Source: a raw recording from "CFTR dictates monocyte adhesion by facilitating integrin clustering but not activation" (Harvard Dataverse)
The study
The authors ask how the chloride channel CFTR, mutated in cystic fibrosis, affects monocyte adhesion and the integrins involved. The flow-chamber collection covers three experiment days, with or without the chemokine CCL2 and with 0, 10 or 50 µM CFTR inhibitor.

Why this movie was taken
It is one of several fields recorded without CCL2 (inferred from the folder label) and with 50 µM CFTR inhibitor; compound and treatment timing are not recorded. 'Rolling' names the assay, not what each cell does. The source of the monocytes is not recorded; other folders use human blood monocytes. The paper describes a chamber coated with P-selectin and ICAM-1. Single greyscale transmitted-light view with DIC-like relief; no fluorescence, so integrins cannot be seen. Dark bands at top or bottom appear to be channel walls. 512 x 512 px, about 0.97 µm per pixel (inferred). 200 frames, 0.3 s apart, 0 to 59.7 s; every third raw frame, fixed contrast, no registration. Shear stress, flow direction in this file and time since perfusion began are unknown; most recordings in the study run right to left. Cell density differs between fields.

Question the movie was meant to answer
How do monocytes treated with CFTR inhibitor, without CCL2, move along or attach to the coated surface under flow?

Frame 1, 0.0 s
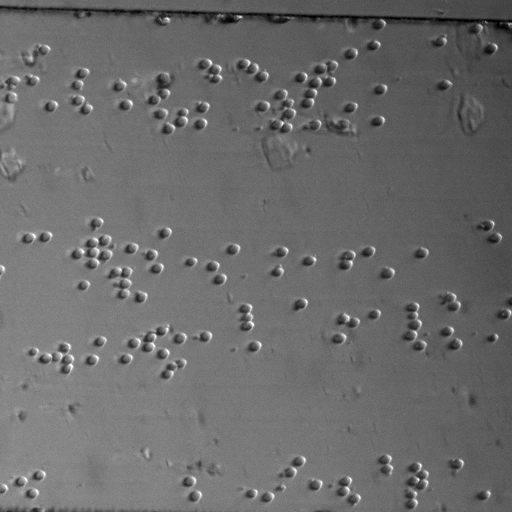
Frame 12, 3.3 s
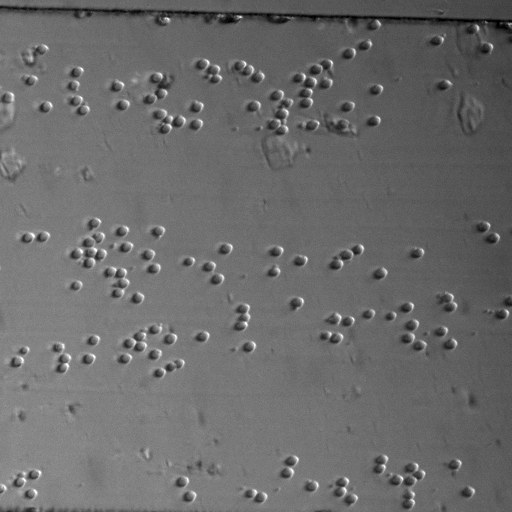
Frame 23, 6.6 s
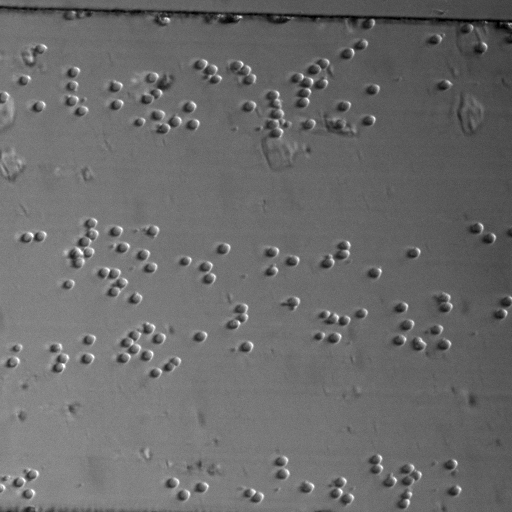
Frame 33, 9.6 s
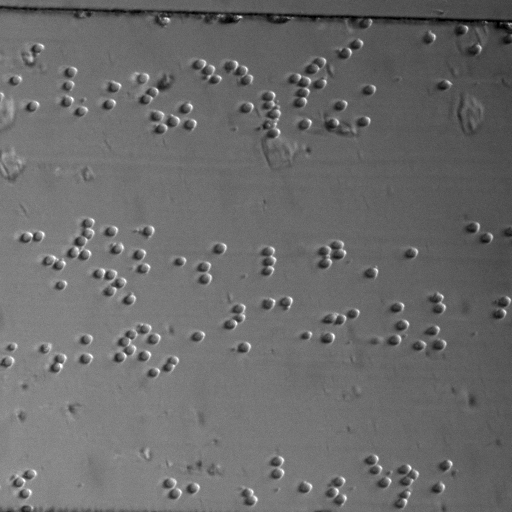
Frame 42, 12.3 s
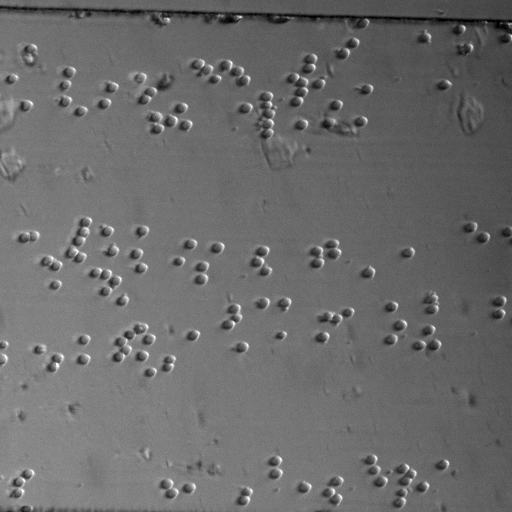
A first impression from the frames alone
A flow-aligned string of rolling monocytes grows in one narrow lane. Seen: two or three cells occupy this lane at the start. By about 42.6 s roughly six lie in a thin line along the flow, and about seven at the end, while the lanes beside it stay almost empty. Notes record likely arrivals at 41.7 and 51.0 s; other cells may simply roll in from upstream. Known: leukocytes can form such strings by secondary capture, when bound cells catch passing ones through L-selectin and PSGL-1. Inference: bound cells may seed capture in their own lane, which would make crowding self-amplifying without chemokine. Counts are by eye from contact sheets.

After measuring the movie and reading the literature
New monocytes settle just downstream of bound ones
A short string of rolling monocytes grew from two cells to seven, three of the five added cells by rolling into view and two by landing, while across this one movie 28 of 37 detected landings had a cell already bound just upstream, a pattern that fits the known process called secondary capture but does not show its cause.

What does not hold comes first. The string was proposed as a lane where bound cells recruit others. It is real, growing from two cells to seven in a minute, but three of the five added cells simply rolled in across the upstream edge. Two landed, at 40.5 and 41.7 s, one between two bound cells and one just downstream of a touching pair. Two events cannot show that the lane feeds itself. The arrival at 51 s landed in a lower lane.

Across the whole movie there is a stronger pattern. Of 37 detected landings, 28 had a cell already bound within 25 px upstream. Chance on the same row predicts 12.0, and chance within 80 px predicts 15.9. Cells only upstream outnumber cells only downstream 23 to 4. Patchy coating should give both sides equally.

I then tried to break this. Artificial landings close to bound cells were recovered unevenly: 59 of 69 with the neighbour upstream, 57 of 81 with it downstream. Corrected for that, the asymmetry keeps p=0.0015. Requiring that every neighbour stays put and exactly one cell is added leaves 9 of 12, against 4.4 locally. At the strictest detection threshold the asymmetry is no longer significant (21 to 11), and the strict subset is 8 of 18, close to chance.

Other movies support it only weakly. Three of five show an excess with the basic detector, one of them without inhibitor. Their strict counts are 8/14, 3/6 and 3/3; pooled asymmetry has p=0.09. Two dense fields show none. Hops and clumps contaminate many events there, and in field 2 reversed time was also strongly one-sided.

The file keeps every third raw frame, with no averaging or registration. A cell could land and hop within 0.3 s, so "landing" means first seen held. Sampling could shift the first recorded position downstream and could contribute to the one-sided pattern; full-rate frames would be needed to exclude it. There is no projection, and a clipped or fixed contrast would not favour one side.

Seen: where cells come to rest. Untested: why. A bond between cells through L-selectin and PSGL-1 and a mere collision that slows the passing cell both fit. Whether CFTR inhibition alters the pattern was not tested.

The nearest paper I opened, the L-selectin review, describes secondary tethering of monocytes to adherent leukocytes and cites a 1998 study of secondary capture on P-selectin, not opened. Only the position counts are left as new. The dataset record does not report them; the source paper could not be read.

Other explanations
1. Rolling in explains most of the string (0.9). For: 3 of 5 added cells tracked from the right edge. Against: 2 of 5 landed.
2. Patchy coating makes the broad bands (0.7) or the landing bias (0.12). For: no landings in y 150-210 or 390-450, where few cells are bound. Against: local null exceeded and excess one-sided. No coating map exists.
3. Collision only: contact slows or steers a passing cell and it binds the substrate without a cell-cell bond (0.4). For: median gap to the nearest upstream cell is 16 px, about one cell diameter. Against: nothing here; it cannot be separated from bond-mediated secondary capture.
4. Detection artefact (0.13 in the main movie; likely a large part of events in the other movies). For: unequal recovery near neighbours (59/69 against 57/81), loss of significant asymmetry at threshold 0.65, field 2 time reversal 31 to 2. Against: strict events 9/12, corrected p=0.0015, main-movie reversal 5 to 3 (only 20 detachments, so weak).
5. CFTR inhibition as cause (0.03). Not tested as a comparison; the same tendency in 1 of 1 no-inhibitor movie (41/94 against 27.0; strict 3/3) argues against it.

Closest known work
PMC6527602 (opened in passages), L-selectin review. It states that L-selectin/PSGL-1 interactions in trans mediate monocyte adhesion through secondary tethering to adherent leukocytes, citing Lim et al., J Immunol 1998;161:2501, whose title names PSGL-1-mediated secondary capture in human monocyte adhesion to P-selectin under flow in vitro. Lim was not opened. Same: monocytes, P-selectin, flow, help from bound cells. Differs: ICAM-1 and a CFTR inhibitor here; a position test here, with no molecular block.
What is left as new: only the landing-position numbers for this assay.

PMC3281875 (not opened; abstract): flow around adherent cells and cell-cell interactions, with leukocytes and tumour cells; relevant to the collision rival.
PMC4928115 (not opened; abstract): neutrophil tethers and slings on P-selectin, not capture by other cells.
PMC13685610 (opened in passages): same group's follow-up on actin cortex and integrin clustering; the passages found do not describe secondary capture.

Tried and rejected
- Lane-versus-lane landing rate: two landings in the lane, too few.
- 40 px neighbour zone in dense fields: saturates.
- 25-60 px zone: 10 to 10, no asymmetry.
- First artificial-landing control (67/80 recovered; 8 up, 8 down) was placed at least 13 px from bound cells and so did not test close neighbours. The close version found unequal recovery, 59/69 against 57/81; p values corrected.
- Time reversal: 5 to 3 in the main movie (n=20, weak); 31 to 2 in field 2, 7 to 3 in field 3, 23 to 11 in no-inhibitor field 2. Detachments may have their own geometry, so this is not a clean control.
- Inhibitor versus vehicle: not attempted, as density and rolling speed differ.
- Literature searches were mostly off-topic.

